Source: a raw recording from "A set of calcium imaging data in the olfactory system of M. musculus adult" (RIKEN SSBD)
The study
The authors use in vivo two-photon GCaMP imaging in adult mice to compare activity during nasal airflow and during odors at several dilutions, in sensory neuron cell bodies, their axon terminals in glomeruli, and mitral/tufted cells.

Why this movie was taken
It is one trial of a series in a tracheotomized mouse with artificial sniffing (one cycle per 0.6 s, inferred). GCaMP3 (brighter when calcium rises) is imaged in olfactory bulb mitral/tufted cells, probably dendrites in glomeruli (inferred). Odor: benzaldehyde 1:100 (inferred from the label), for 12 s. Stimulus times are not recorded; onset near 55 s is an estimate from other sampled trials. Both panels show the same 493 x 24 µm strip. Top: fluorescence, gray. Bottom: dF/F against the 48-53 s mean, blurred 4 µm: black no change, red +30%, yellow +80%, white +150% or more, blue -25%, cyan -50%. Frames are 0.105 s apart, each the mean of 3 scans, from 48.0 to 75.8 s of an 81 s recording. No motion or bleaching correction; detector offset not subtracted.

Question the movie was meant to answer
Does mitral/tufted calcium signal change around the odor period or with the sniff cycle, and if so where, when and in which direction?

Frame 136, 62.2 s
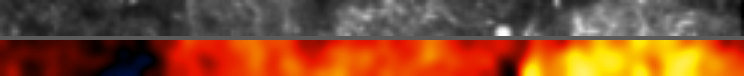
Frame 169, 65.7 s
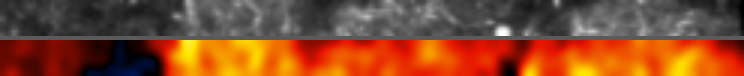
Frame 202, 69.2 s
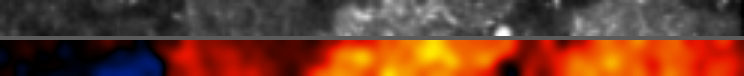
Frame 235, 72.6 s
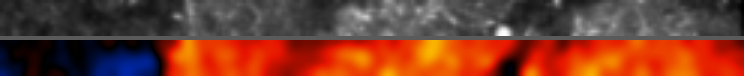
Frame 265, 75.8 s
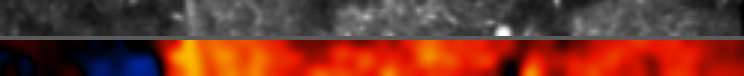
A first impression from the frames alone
At odor offset the center rises while both flanks fall, and recovery is weakest nearest the center. Frames: between 67.1 and 67.8 s the central tufts jump from about 32% toward 60%. The third group drops, and the spot beside the bright body fades into a dim band at 67.8-69.4 s. As the center later eases to about 47%, both flanks return (spot visible again from about 70-71 s, third group from about 70 s). Within the third group the recovered level falls toward the center: about 45% far from it, 30% in the middle, 23% at the near edge (note values). Inference: a central afterdischarge could laterally inhibit its neighbors through periglomerular or short-axon cells, so the flank dip would be an active surround as well as loss of odor drive. The notes treat these courses separately. Alternative: each glomerulus simply loses odor drive and recovers independently.

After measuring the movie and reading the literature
Odor's end lifts one patch, dips its neighbors
When the odor presumably stops, one patch of smell-circuit dendrites brightens while certain neighbors dim and then partly recover, in all four trials of one field, and the dimming can be explained by each neighbor missing its next odor-driven sniff response.

In all four trials of this one field, the centre brightens at the inferred end of odor while the third group (160-205 um) and the spot dim and later recover. In the main movie the centre goes from 31% to 60% above baseline, the third group at 160-185 um from 46% to 20% and back to 40%, and the spot from 35% to 10% and back to 35%. That much is seen. The bright body shifts by 1 um or less with no jump. Averaging three scans and blurring by 4 um cannot make opposite signs in areas tens of micrometers apart, though they limit timing to about 0.1 s, and stray light probably raises dF/F in the gap beside the centre. Stimulus times were not recorded.

The cause is untested. Whether the centre actively suppresses its neighbors needs a block of inhibition or silencing of the centre, neither possible here. Several measurements favor that idea and must be stated. The centre departs first, at 0.0-0.1 s, against 0.11-0.21 s for the third group and 0.22-0.32 s for the spot where detected. The fraction of signal lost grows toward the centre in four of four trials, more weakly after normalising to the initial odor response. The third group's recovery roughly parallels the centre's decay in three of four.

A simpler account covers most of this. Each falling region has its own phase in the sniff cycle, and each departs at about the moment when its next odor-driven rise was due: far field first, then third group, spot, and right territory. Missing one odor inhalation predicts that order without a surround. The far field, about 180 um away, loses three quarters or more of its signal at once. The right territory peaks briefly and mostly declines without recovering. The trial with the smallest centre rise has the largest third-group fall, though that trial drifts. Detrended correlations with the centre change sign between trials.

The centre's rise remains unusual: it begins ahead of the centre's own sniff phase and mostly loses the sniff rhythm for seconds. Release from other odor-driven glomeruli, or a sensory after-response, would fit; the data cannot separate them.

The nearest paper opened reports mitral/tufted cells excited by falling concentration (PMC6397952). OFF juxtaglomerular cells (PMC3578271) and heterogeneous glomerular output to benzaldehyde and other odors (PMC11908152) are also known. Mapping finds lateral inhibition sparse and without short-range order (PMC6367436). What is left is the opposed pattern across adjacent territories in one field. The source paper was not found, so whether it plots this is unknown. Sensory-terminal imaging in the same field would be the first discriminating test.

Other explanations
1. Centre actively inhibits its neighbors (first reader), about 15%. For: centre departs first in 4 of 4; depth gradient in 4 of 4; opposed slow courses. Against: departure order already predicted by sniff phase, the far field falls most completely, the right territory is spared, no dose relation, absolute regain has no consistent distance trend on the left (rho -0.21 to 0.27). It could add to odor loss and is not excluded.
2. Neighbors or other odor-driven glomeruli restrain the centre, which is released at offset, about 18%. For: the centre's response is modest and grows during odor, and it rises as the far field collapses, ahead of its own sniff phase. Against: it departs before the adjacent third group and spot fall, so the release would have to come from other, earlier glomeruli.
3. Motion, focus, display or averaging, about 3%. Bright-body shift is 1 um or less with no jump, and signs are opposite in adjacent areas.
4. Falling concentration through a non-monotonic dose curve, a sub-form of the best account; fits the right territory's brief peak, untested.

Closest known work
Nearest: PMC6397952 (passages opened). A subset of mouse mitral/tufted cells responds to concentration decrements, likened to OFF responses. Same: output neurons excited as odor falls. Differs: spikes, sniff-scale steps, no neighboring glomeruli. Left as new: the seconds-long opposed pattern across adjacent territories in one field.
PMC3578271 (passages opened): OFF and inhibited juxtaglomerular cells. Same: calcium rise at offset. Differs: single cells, short pulses.
PMC11908152 (passages opened): mitral/tufted glomeruli, benzaldehyde among the odors, non-monotonic responses explained by intra- and interglomerular inhibition. Differs: amplitude during odor, awake mice; no offset surround in the passages read.
PMC6367436 (passages opened): lateral inhibition sparse, spatially unorganized, roughly constant to 1 mm. Bears against a short-range gradient.
PMC8059884 (passages opened): suppressed mitral/tufted calcium nearly always accompanies suppressed glutamate input; slow returns after offset occur.
PMC3610170 (passages opened): apparent offset responses from sniff bursts in awake mice; here sniffing is artificial (inferred).
PMC4585128 (not opened, abstract only): habituation from reduced peripheral input.

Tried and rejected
My first draft said that flanks fall before the centre rises; withdrawn, because first-departure times with pseudo-offset controls (0-1 hits of 10 per region) show the centre leading. Frame-by-frame correlation: strong only through the shared slow trend. Trial-minus-mean residuals: inconsistent (+0.59, -0.34, -0.29 at x 160-185). Single-threshold departure without controls: some hits before offset. Loss of sniff rhythm in the near flank as a sign of inhibition: rejected, since the excited centre loses it too (1-4.5 against 10-15 before odor). The far edge of the third group (x 112-135) has no detectable departure in trials 11, 12 and 14 by this test. One script failed on syntax and was redone.

